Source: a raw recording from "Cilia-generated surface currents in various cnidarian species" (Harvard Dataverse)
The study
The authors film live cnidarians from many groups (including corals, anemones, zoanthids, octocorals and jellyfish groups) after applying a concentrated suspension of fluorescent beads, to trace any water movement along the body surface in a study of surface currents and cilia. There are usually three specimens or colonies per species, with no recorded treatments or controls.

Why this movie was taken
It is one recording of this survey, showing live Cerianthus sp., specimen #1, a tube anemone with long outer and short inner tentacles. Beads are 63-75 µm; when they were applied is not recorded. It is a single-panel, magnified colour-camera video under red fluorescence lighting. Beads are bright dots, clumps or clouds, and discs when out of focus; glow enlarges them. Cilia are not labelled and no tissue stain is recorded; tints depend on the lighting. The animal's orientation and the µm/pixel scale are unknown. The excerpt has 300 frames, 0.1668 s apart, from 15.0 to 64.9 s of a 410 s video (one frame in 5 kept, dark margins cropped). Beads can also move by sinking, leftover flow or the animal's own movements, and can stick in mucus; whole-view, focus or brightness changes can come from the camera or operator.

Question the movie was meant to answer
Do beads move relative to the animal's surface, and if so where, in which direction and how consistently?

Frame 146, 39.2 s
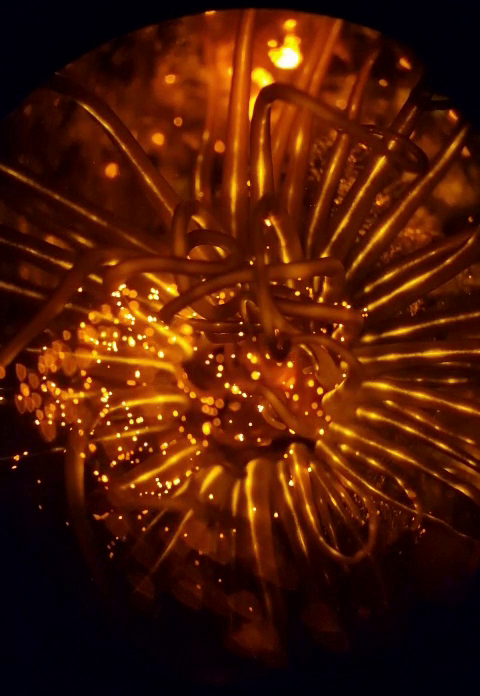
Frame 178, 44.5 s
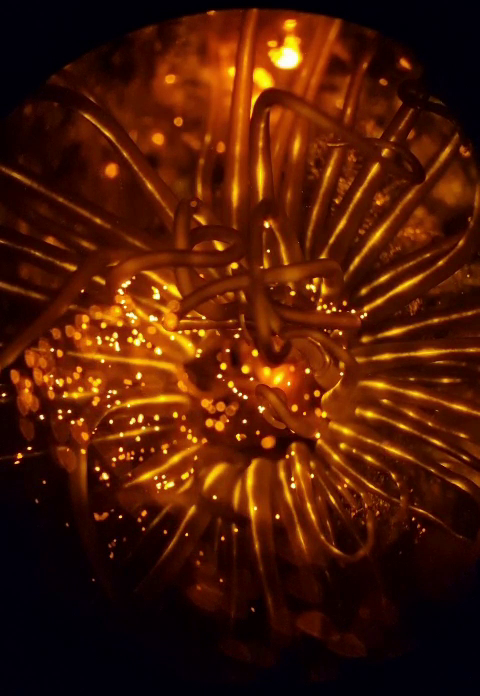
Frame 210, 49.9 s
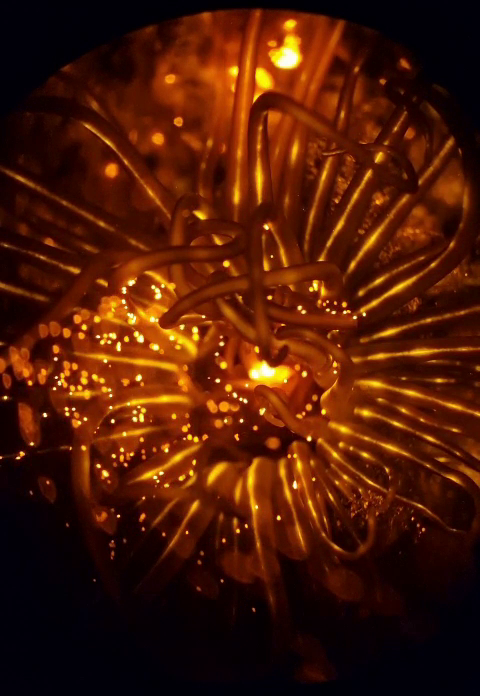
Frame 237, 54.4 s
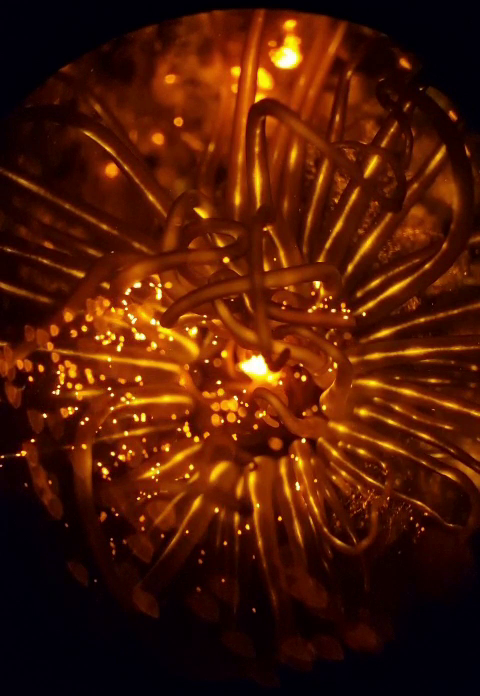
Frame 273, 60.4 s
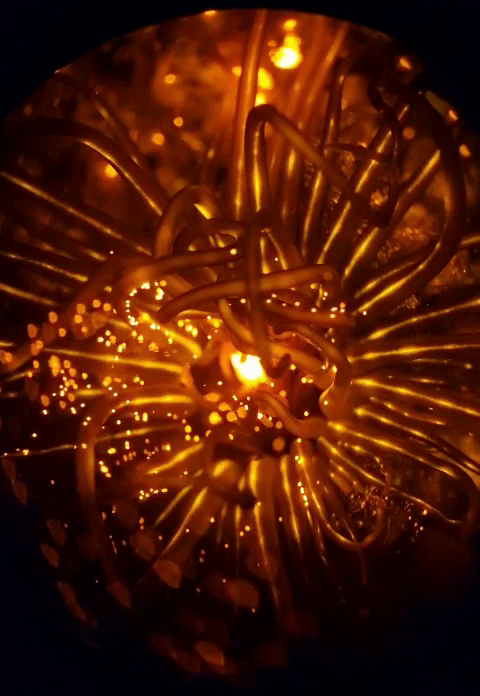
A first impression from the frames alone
A deep glow near the mouth becomes the animal's brightest patch with no visible bead stream feeding it. Seen: a diffuse glow appears behind sharp beads at about 35 s. It gains compact bright spots at about 43 s, spreads strongly to about 49 s and shifts toward the beaded flank. It brightens before the neighbouring tentacle tilts away at about 47 s, so that uncovering did not start it. Known: anthozoans can swallow particles or eject them from a ciliated pharynx. Inference: a dense bead clump rising in or exposed by the mouth fits best, meaning beads were swallowed before the excerpt and are now presented or expelled. Mucus-bound beads lifted on hidden labial tentacles, or fluorescent pharynx tissue turned outward, also fit.

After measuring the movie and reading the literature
Bright patch emerges amid a tube anemone's tentacles
In one film of one bead-covered tube anemone, a hidden glow between the central tentacles grew over about 30 seconds into the brightest patch on the animal; it is probably a clump of tracer beads, but the film does not prove that, or show whether it was swallowed, spat out or simply uncovered.

What this glow is made of could not be proven: a bead-free control and the remaining 345 s of video were not available, and two indirect tests failed their controls. What is solid is one event in one animal.

Between about 31 and 63 s a diffuse orange light appears behind sharp beads among the short inner tentacles, gains two compact cores, and becomes a saturated mass. Its filtered signal rose more than fifty-fold from 35 s, while tissue and whole-frame references stayed within a few per cent, so camera gain is not the cause. It is visible in raw frames; filtering, sampling and excerpting did not create it, although the excerpt hides its origin and fate.

The first reader was right that the adjacent tentacle did not uncover it. At 40-47 s the tentacle's edge held or advanced in 6 of 8 measured columns, with a 6-px retreat in one, yet fixed pixels beside it brightened two- to three-fold. The light then moved towards the beaded flank faster than all 35 neighbour tracks before 55 s, but not than 9 of 22 afterwards. No feeding stream was found: near the centre 4 of 20 and 5 of 18 tracks went inward, 8 and 10 outward. Supply beneath tissue would be invisible.

A dense bead clump remains the best explanation, at about 65%, because of its separate cores and a brightness that no other tissue in view reached. Against it, the tint does not separate beads from tissue (158 and 29 objects), the early glow is redder than every bead-like object, and the apparent lighting of neighbouring bands is matched by about one in ten control boxes and disappears in differences. Tissue turned outward therefore stays a serious rival at about 20%.

The mouth is not identified, and no swallowing, gathering or release is filmed. Lifting by labial tentacles, rising from the mouth and passive uncovering all remain open; the first reader's 'swallowed before the excerpt and now expelled' is untested.

The source paper used one Cerianthus, found no surface currents in ceriantharians, and cites inner tentacles as carrying food to the mouth. It does not mention this event in the passages read. Sea anemones are known to swallow and egest plastic, over hours. At most this is a new instance of ordinary particle handling around the mouth, unreplicated. Following the patch through the rest of the video would decide it.

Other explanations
Probabilities sum to about 100%. 1) Bead clump handled, lifted or gathered by labial tentacles, about 30%. FOR: such tentacles surround it, and the source paper cites inner tentacles as carrying food. AGAINST: none is seen holding it, and few beads approach. 2) Bead clump rising in or expelled from the mouth, about 20%. FOR: steady emergence without visible supply. AGAINST: mouth not identified, no swallowing or release filmed. 3) Stationary bead clump passively uncovered by other tissue, about 15%. FOR: thin tissue and tentacles move throughout, and one of the occluder columns did retreat 6 px. AGAINST: the main occluder edge held or advanced in 6 of 8 columns, and the light outran 35 of 35 neighbours before 55 s. 4) Fluorescent pharynx or other tissue turned outward, or tissue lit more strongly as it rises, about 20%. FOR: early glow redder than any bead-like object, tint overlaps tissue, no bead-free control. AGAINST: compact cores and brightness beyond any other tissue in view. 5) Other material such as food or debris, or a mixture, about 12%. 6) Camera exposure or focus, about 3%. AGAINST: references flat, nearby beads stay sharp.

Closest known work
Nearest opened: PMC13111671, same dataset: no surface currents in Ceriantharia, cited tentacle transport of food to the mouth. What is left as new is only the filmed emergence of a bright, probably bead-made patch in that one animal. PMC12998434 (opened): sea anemones swallow and egest PVC pellets after 7-10 h on average; same general ability, but a different group, mm-sized pellets and hours, so it does not support rapid expulsion here. PMC11816139 (opened by keyword): Exaiptasia plastic consumption, no egestion passage returned. PMC6890796 and PMC8010021 (abstracts only, not opened): microplastic ingestion by corals. PMC10290448 (abstract only): cerianthid stinging capsules, no behaviour. No openly licensed paper found filming this at a cerianthid mouth; searches covered PMC titles and abstracts only.

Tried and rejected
Camera gain: rejected by reference patches. Withdrawal of the nearest tentacle as the start: rejected for 40-47 s, with 1 of 8 edge columns retreating. Visible bead convergence: not found. Withdrawn from my first draft: tint as evidence for beads over tissue, and neighbour lighting as evidence for a moving lamp; both failed per-object or control-box tests. Narrowed: 'faster than the beads around it' holds before 55 s only. Onset by filtered green maximum was late (frame 183) because passing bead groups raise its baseline; quartile red used instead. The red version in a check crashed and was replaced in a check. Could the processing have produced it? No: raw frames show it without filtering or averaging; one-in-five sampling cannot create a 30-s trend, and no duplicate frames were found. The excerpt does hide what preceded 15 s and followed 64.9 s. The median filter and saturation distort the size and centroid, not the presence. Literature searches for cerianthid feeding or bead egestion gave nothing closer.

